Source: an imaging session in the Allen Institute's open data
# A motor cortex neuron returns to its resting activity as rewards get harder to earn

While the mouse sat at rest, one neuron in its motor cortex was among the most active of the 322 recorded. That neuron was then put in control of a water spout: the more it fired, the faster the spout came. Within a few trials its activity fell by half. It stayed low for eight minutes, during which water was easy to get. Then, shortly after the first failures, its activity more than doubled and stayed high.

Measured from the start of the task, this looks like a neuron learning to fire more. Measured from rest, it is a neuron returning to where it began. The surrounding circuit barely changed, and kept repeating a sequence tied to the spout's arrival, licking and the end of licking. All of this comes from one session in one mouse, so the mechanisms offered below are interpretations.

## The circuit and the experiment

The upper layers of motor cortex contain excitatory neurons that combine sensory and other long-range input, excite each other locally, and drive the deeper neurons that send out motor commands. Inhibitory interneurons hold their firing in check. In ordinary motor learning it is hard to know which of these cells matter for success. A brain-computer interface settles the question by making reward depend on one chosen cell, the conditioned neuron. In earlier work with this task, that neuron, picked from among the most active, raised its activity within tens of trials while most neighbours changed little (Daie and colleagues, 2026, bioRxiv preprint).

Here a head-fixed, 16-week-old female mouse was in her thirteenth logged session. Her excitatory neurons carried the calcium indicator GCaMP6s, which brightens when a cell fires. A two-photon microscope viewed a square of primary motor cortex about 830 µm wide at a depth of 105 µm, near the top of layer 2/3. It showed 322 cell-sized sources with repeated, clear calcium transients, the flashes that probably mark bursts of spikes. Activity is given as ΔF/F, the percentage rise over baseline brightness, after removing the glow of the surrounding axons and dendrites, or neuropil. Timings allow for an offset of about 0.3 s between the imaging and behaviour clocks, inferred from the tiny image jolts that licks cause.

Each trial began with a sound. The conditioned neuron's fluorescence, neuropil glow included, then stepped the spout toward the mouth within about 0.2 s. If the spout covered about 13 steps within 10 s, a lick released water. The mouse succeeded on 97 of 112 trials in 18 minutes. Seven minutes of rest preceded the task and three and a half followed it. At the start and end of the session, a laser stimulated 50 other neurons one at a time through the light-gated channel ChRmine, to probe their influence on the circuit.

## The conditioned neuron went quiet while water was easy

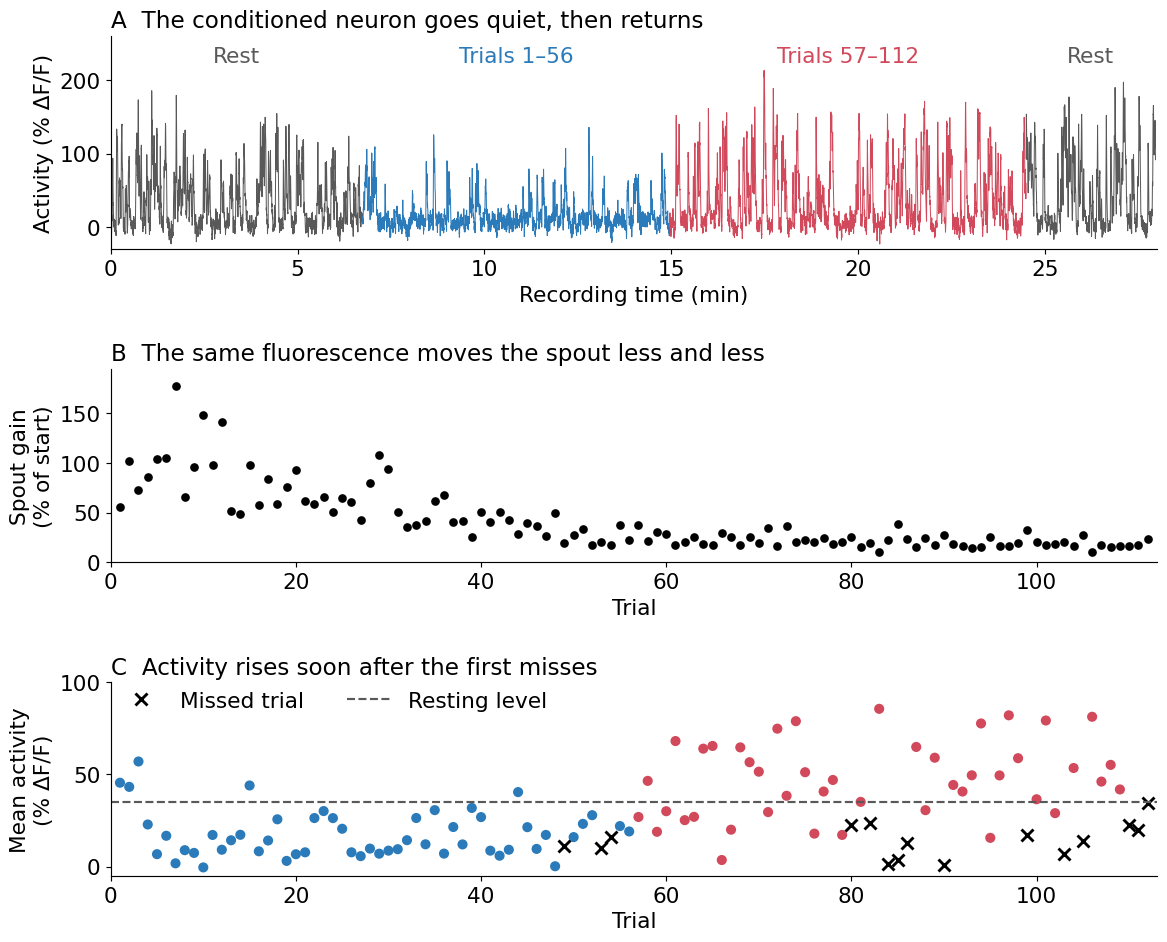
At rest the conditioned neuron produced 11 transients a minute and averaged 35% ΔF/F. Over the first 56 trials it produced 4.4 a minute and averaged 17% (panel A). The fall took about four trials. Relative to each cell's own variability, it was the largest fall among all 322 neurons, and it ran against the population, whose transient rate nearly doubled during the task.

The quiet cost the mouse little. She won all of the first 48 trials, and 76% of the spout's steps in those trials came while the neuron was near baseline. The interface was evidently sensitive enough for background fluorescence and noise to bring the spout in. Perfect performance at this stage therefore says little about control of the cell.

The probable cause of the fall is a change of circuit state. The neurons recruited by the task would also recruit interneurons, which could suppress a cell that receives little task-related excitation of its own. The cell might instead have lost an input that is active at rest. Interneurons were not visible, so both remain possible.

## After the first misses it returned to its resting level

The task grew harder through its first half. By about trial 50, a given rise in fluorescence moved the spout only about a fifth as far as at the start (panel B above). This fall in gain is inferred from the spout's movements and presumably reflects adjustments to the interface. The mouse missed trials 49, 53 and 54.

Around trial 58, some 100 s after the first missed trial began, the neuron's activity stepped up (panel C above; the step could lie between trials 55 and 72). In the second half of the task it produced 9.8 transients a minute and averaged 37% ΔF/F. That is 2.2 times its first-half level, yet indistinguishable from its 35% at rest. The mouse won 23 of the next 24 trials from trial 57 on. In the final rest period the cell remained active, at 46%.

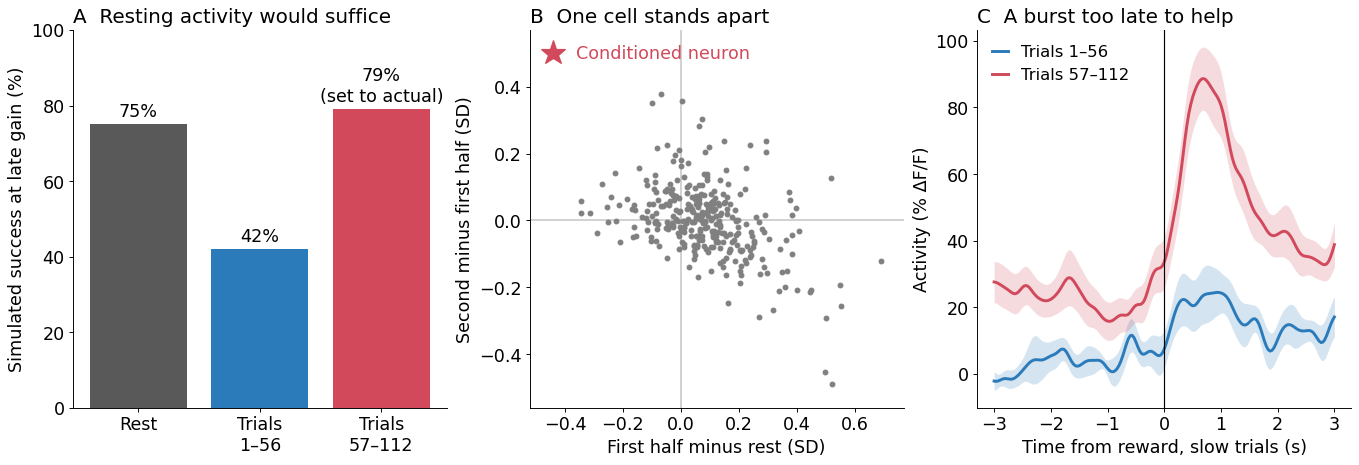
The recovery mattered for reward. In a simulation of the harder interface, tuned to match the 79% of trials actually won in the second half, the neuron's first-half activity would have won about 42% (panel A). Its activity at rest, recorded before the task began, would have won 75%. Different assumptions about the interface put the resting figure at 72 to 83% and the first-half figure at 20 to 55%. The cell needed no new pattern of firing to do this well.

Nor did it acquire a response to the starting sound. Its activity changed by only 4 percentage points after trial onset, well within chance. The simplest reading is that a sustained suppression was lifted, or a sustained drive restored, once trials began to fail.

One result limits that reading. Success fell to 21 of the last 32 trials, as the surrounding neuropil dimmed by 10% and the spout's creep between bursts slowed from 1.5 to 1.0 steps a second. This second run of failures brought no further increase: activity held at 37%. The mouse may have exhausted an easy adjustment, or been less thirsty. With only one upward step in the session, its closeness to the first misses could also be coincidence.

## The recovery was largely confined to that cell

The conditioned neuron rose by 0.5 standard deviations of its own signal between the two halves, more than any other cell (panel B above). The runner-up rose by less than 0.4 and the median cell did not change. The population produced 1.49 transients per cell per minute in the first half and 1.51 in the second. The 16 neurons within 100 µm of the conditioned cell showed no average rise.

A mouse losing interest might let her whole cortex slide back toward rest, carrying this cell along. There was a weak trend of that kind: cells that preferred rest tended to rise later in the task (rank correlation 0.25). But the 20 other neurons most suppressed by the task regained only about a tenth of their lost activity, while the conditioned neuron regained all of it.

Optical changes are also an unlikely explanation. The cell's baseline brightness was nearly the same in both halves, the neuropil around it grew no brighter, and nearby lick-related neurons did not grow stronger. The image did shift subtly about half a minute before the step. However, a similar shift was present in early trials when the cell was quiet, and at least half the rise remains after allowing for slow image changes.

The neuron was a loose member of its network. The other cells together predicted at most 10% of its moment-to-moment variation, at rest or in the task. A selective change might be easier in such a cell, if its main drive comes from outside the imaged layer. That drive could accompany a posture or small movement that the mouse resumed. No body movements other than licks were available to test this.

## The neuron also gained a burst that came too late to help

The second half was not simply rest over again. From 0.3 to 1.1 s after reward the conditioned neuron now averaged 82% ΔF/F, compared with 21% in the first half.

The cell's own firing brings the reward, so some activity near that moment is inevitable. Slow trials, lasting six seconds or more, separate the two, because the spout often crept in while the cell was nearly silent. On 19 such trials in the second half, activity jumped from 15% a second before reward to 83% after it (panel C above). On 12 slow trials in the first half it went only from 2% to 23%. Simulated trials, in which the cell drives the spout but receives nothing back, give a rise of less than 10 points.

This burst peaked about 0.7 s after reward, when the spout had already arrived. It could not have earned that reward. The experimenter's notes describe the cell as reward tuned, and the small early response suggests that the input was there all along. A plausible guess is that one rise in excitability both restored the cell's spontaneous bursts and let a weak licking or reward input reach threshold. Strengthening of that particular input would look much the same.

## The surrounding circuit followed the spout and the tongue

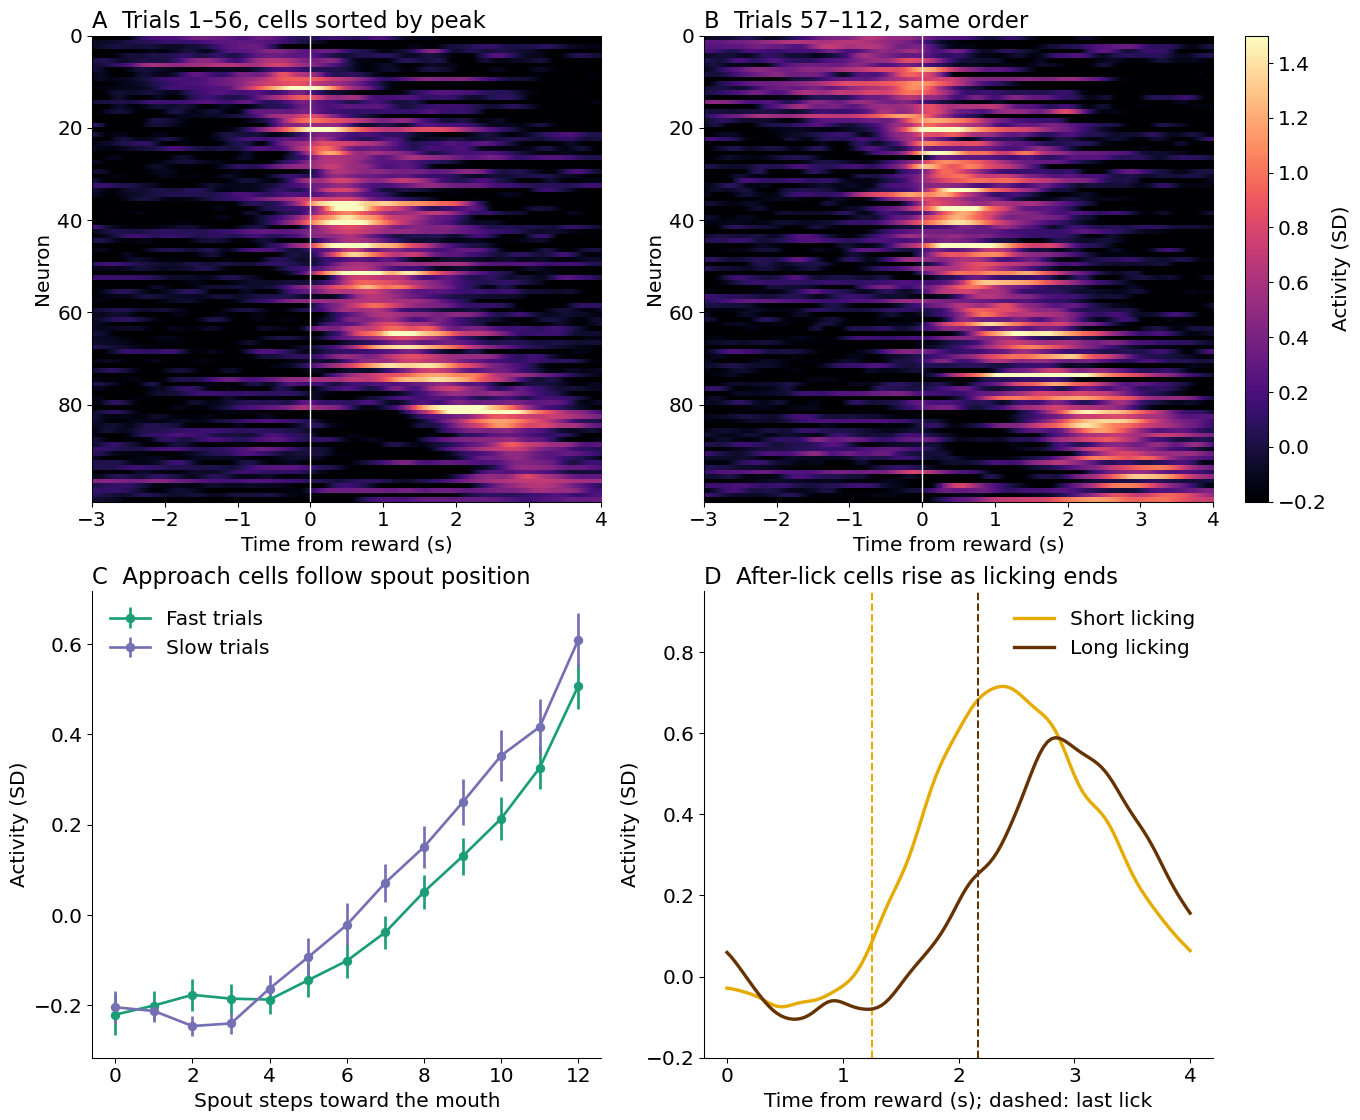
Transients in 114 of the 322 neurons (35%) were timed to the seconds around reward, where chance would give about three. Only a handful increased their transients after the starting sound. Apart from the conditioned neuron, about 100 cells had a clear peak near reward, and their peaks formed a continuous sequence that can be divided into three stages.

Twenty-six approach cells peaked as the spout arrived, typically 0.1 s before reward. Their activity climbed as it came closer, along a similar curve in fast and slow trials (panel C). Spout position explained 42% of the variation in their joint activity on held-out trials and elapsed time only 13%, although time remaining before the first lick explained about 30%. These cells may sense the approaching spout, which the mouse can feel with her whiskers in the published apparatus, or they may prepare the lick. Either way, the local circuit carries a running report of the spout's progress.

Forty-eight lick cells peaked typically 0.7 s after reward. A few failed trials suggest that they follow the action more than the water. On three misses the mouse licked the almost-arrived spout five or six times without reward, and these cells gave 91 to 126% of their usual response. On eleven misses with no lick contact they averaged under 10%. Motor commands or touch from the tongue and jaw are their likely drive.

Twenty-five after-lick cells peaked typically 2.6 s after reward. The mouse usually stopped licking at about 1.5 s, and these cells were halfway up their rise about a quarter of a second later. When licking lasted longer they rose later, by roughly 0.6 s for each extra second (panel D). They are thus tied at least partly to the end of the action. They might be released from inhibition as licking stops, or accompany whatever follows it, such as swallowing or a shift of posture.

The sequence survived the fivefold fall in gain (panels A and B). A typical cell's response profile correlated at 0.84 between the two halves, close to the 0.88 between alternate trials, and its peak moved by only 0.17 s. The three kinds of cell were intermingled, with little if any clustering: 43% of pairs within 100 µm shared a stage, against 36% by chance.

## Rest and task drew on different, sparsely firing cells

The sequence was dependable as a whole although most of its members were not. The median member gave a clear transient at its preferred moment on only 16% of rewards, and only about one in ten did so on more than half. Across all 322 neurons, the median rate during the task was 0.7 transients a minute, and the busiest tenth produced 41% of them. A typical transient roughly doubled the cell's brightness for about a second. Single spikes were probably missed, so these figures describe bursts.

Many more cells were quieter still. Among 28 cell bodies that the laser could drive strongly, 13 gave fewer than eight natural transients in 28 minutes of rest and task. They could fire, and their indicator worked, but they rarely burst on their own. A similar pool of silent but excitable neurons is known from layer 2/3 of sensory cortex (Gauld and colleagues, 2024, Neuron).

The task changed which cells were active. Counting only changes too large for chance, it more than doubled the transient rate of about 90 neurons and more than halved that of about 18. A cell's rate at rest only weakly predicted its rate in the task (rank correlation about 0.2), although rates agreed between the two rest periods (0.60) and between the task's halves (0.72). The conditioned neuron's early decline put it in the suppressed minority.

Cells at the same stage of the sequence correlated at about 0.1 during the task, against roughly 0.01 for all pairs. Much of that came from shared timing, since their reward-to-reward fluctuations correlated at only 0.04. At rest most approach and lick cells fell nearly silent and their correlations vanished. Only the after-lick cells kept some joint activity (0.04 to 0.06), as expected if they accompany a movement that also occurs outside the task. The other two groups appear to be assembled by common input when the spout comes.

## Stimulating one neuron had a short reach, before and after the task

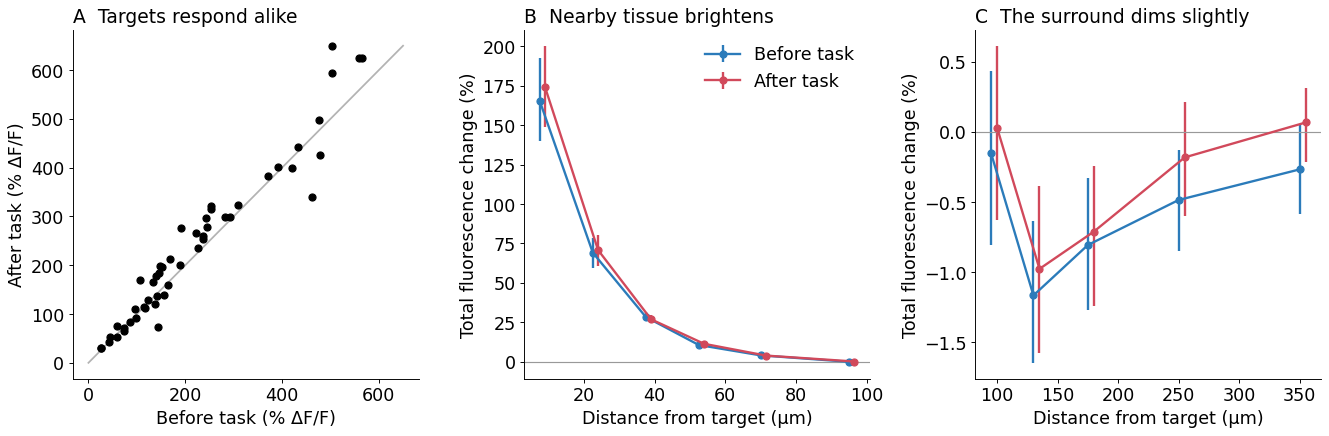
Each target received about 20 stimuli of 92 ms in each round. The median response was 166% ΔF/F before the task and 200% after, although the typical target gained less than a tenth, and strong targets stayed strong (correlation 0.97; panel A). Imaging power was higher in the second round, so the small increase need not be biological.

The effect faded quickly with distance (panel B). Total fluorescence rose by about 28% at 30 to 45 µm and by 4% at 60 to 80 µm. Beyond 30 µm almost all of this was neuropil, probably including the target's own branches. Closer cells may have been excited directly by the light.

From 110 to 300 µm the tissue dimmed by 0.7% relative to more distant tissue (95% interval 0.4 to 1.0%; panel C). This too was mostly neuropil, and was not reliable in the active cell bodies alone. A narrow excitatory centre with a broad suppressive surround is known from auditory and parietal cortex (Khoury and colleagues, 2025, Journal of Neuroscience). The probable route is through interneurons that the target excites. The same route could let many task-active cells quiet the conditioned neuron, though this session does not show that link.

Strong influence on individual cells was rare. Among 15,685 pairings of a target with a neuron more than 60 µm away, nine showed clear excitation in both rounds, where chance would give about one. Seven spanned more than 300 µm. They could reflect horizontal connections, but could also arise if the mouse sensed some of the stimuli.

The surround did not change detectably across the task. Pairwise influences, including those onto the conditioned neuron, were too noisy to show a change, correlating at only 0.04 between rounds. Daie and colleagues did find connectivity changes with learning, using groups of ten targets and comparing across days. Here the conditioned neuron was never a target, and no target lay within 80 µm of it. Its own synapses could have changed unnoticed.

## What this session suggests

In this experienced mouse, one neuron's activity doubled soon after the task became hard enough to fail, while the circuit around it kept its level and its timing. What the cell already did at rest would have earned about as much water. It may be that some rapid learning of this kind consists of releasing a cell from the suppression that task engagement imposes. If so, neurons that are busy at rest and quiet in the task should be especially easy to condition, and should tend to level off near their resting activity, as this one did.

